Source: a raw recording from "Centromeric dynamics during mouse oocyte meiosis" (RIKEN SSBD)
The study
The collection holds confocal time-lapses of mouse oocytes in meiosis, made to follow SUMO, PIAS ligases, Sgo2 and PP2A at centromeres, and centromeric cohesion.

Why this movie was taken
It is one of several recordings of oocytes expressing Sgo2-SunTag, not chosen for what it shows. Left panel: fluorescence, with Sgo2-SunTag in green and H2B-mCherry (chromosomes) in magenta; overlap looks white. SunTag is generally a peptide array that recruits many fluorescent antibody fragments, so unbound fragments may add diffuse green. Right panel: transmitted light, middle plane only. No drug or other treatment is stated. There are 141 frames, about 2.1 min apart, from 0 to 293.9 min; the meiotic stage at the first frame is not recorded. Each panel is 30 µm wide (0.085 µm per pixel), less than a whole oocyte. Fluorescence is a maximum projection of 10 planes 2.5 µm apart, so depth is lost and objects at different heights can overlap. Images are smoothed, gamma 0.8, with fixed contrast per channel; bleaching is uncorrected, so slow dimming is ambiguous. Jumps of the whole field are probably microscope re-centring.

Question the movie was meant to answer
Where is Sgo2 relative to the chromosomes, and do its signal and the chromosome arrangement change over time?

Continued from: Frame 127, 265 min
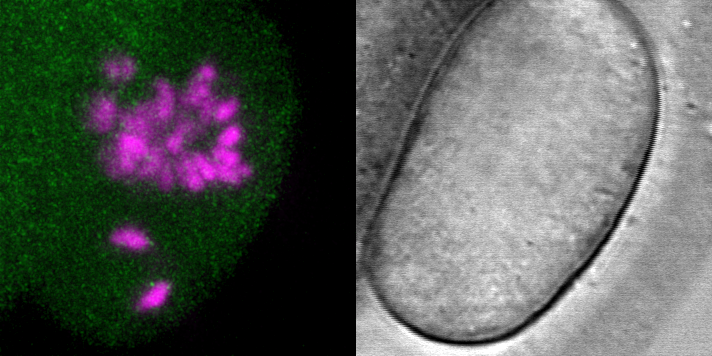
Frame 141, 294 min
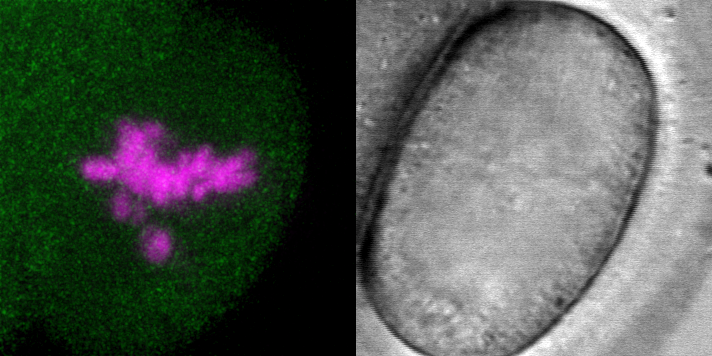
The polar body's chromosomes scatter once more and then gather into a plate-like band, still without dividing. The cluster splits into uneven groups by 269 min, and separate rods spread toward the outer cortex by 279 and through the cytoplasm at 283. Most draw in again by 290, and by 294 they form a band about 15 µm long, with two or three bodies left to one side. Repeated gathering and dispersal fits a weak spindle that captures chromosomes but cannot keep them aligned. The final band resembles the one at 172 min, which later opened, so it need not be stable metaphase, and tilt may sharpen its shape.

Sgo2-SunTag is clearest at 269 min, as a small spot where two rods face each other, fitting neighbouring centromeres. Rod-end signals at 279–283 min are near haze level, and the final band shows no distinct spots, though crowding could hide weak ones. The polar body stays oval with no furrow or nucleus. The oocyte's own set remains out of view, leaving its meiosis II Sgo2 unanswered.

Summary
In meiosis I, kinetochore fibres pull homologous centromeres toward opposite poles while arm cohesin resists; from other work, Sgo2–PP2A protects centromeric cohesin when separase cleaves the arms. From 0 to 78 min the bivalents stay in loose, mobile prometaphase-to-metaphase order, making and breaking contacts. Over the first 36 min the spindle swings by about 100°, from pointing at the nearest cortex to lying roughly parallel to it, and then holds that angle. At 57–61 min the bivalents circle back by about 20° with little turning of the spindle's long axis. Sgo2-SunTag caps tapered tips on both poleward sides.

Bivalents stretch at 80 min, part into smaller bodies at 82 and form two groups by 84, so the movie contains anaphase I. Sgo2-SunTag is still on both separating sets at 82 min and is lost by 86, as the cortex notches. The sets reach about 24 µm apart by 94 min and the oocyte forms a polar body. Afterwards only the polar body's set is followed. Its chromosomes stay condensed, turning, opening, scattering and regathering to 294 min without completing a division.

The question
The movie answers this largely. Before anaphase, Sgo2-SunTag sits in compact spots at bivalent tips, consistent with centromeres (0, 50 and 71–78 min), although no centromere marker confirms it. Flicker of single spots reflects depth and orientation. At anaphase I the spots are bright at 80 min, dimmer but still numerous toward the poleward sides at 82, few and weak at 84 and gone at 86, while chromatin and haze persist; bleaching is therefore unlikely. Two companion oocytes (L17 and L18) also lose their spots around anaphase I. Release, degradation or a fall below detection cannot be distinguished, because the haze may be free antibody fragments. In the polar body, rod-tip spots rise above the haze from about 190–195 min, mainly to 220 and again at 233–249, 265 and 269 min. Earlier, brighter chromosomes lacked them, so some Sgo2 probably returns, as endogenous Sgo2 does on the way into metaphase II [PMC12436617]. The chromosome rearrangement is clear, but the oocyte's meiosis II set is never followed.

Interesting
1. The polar body's chromosomes gather and scatter repeatedly (172–294 min) and form no nucleus. This could mean a weak spindle persists under sustained CDK1 activity. Up to about 18 bodies can be told apart at once, which fits 20 dyads. In one companion recording (L17) more than 30 bodies scatter after anaphase I, so early loss of sister cohesion is worth considering too. I am confident of the rearrangement and unsure of the cause. Labelled tubulin, a CDK1 sensor and centromere labels to show whether sisters stay paired would test it.

2. The meiosis I spindle turns inside the oocyte. The cortex changes direction by only about 30° while the spindle turns about 100°, so an in-plane roll of the whole oocyte cannot explain most of it; tipping in depth remains possible. Actin forces might drive the turn. Labelled spindle poles and acute actin inhibition would test this.

3. The polar body looks large, roughly 20 by 30 µm in the transmitted-light plane at 294 min. Anaphase began with the spindle strongly oblique to the nearest cortex, and the furrow appeared within about two minutes of the homologues parting. From other work, non-perpendicular spindles furrow early and can divide the oocyte less unequally if they do not move into a protrusion [PMC6168559]. I hold the link weakly, since flattening could widen the outline and the whole oocyte is not seen. Whole-oocyte volumes compared with spindle angle at anaphase, including uninjected controls, would test it.

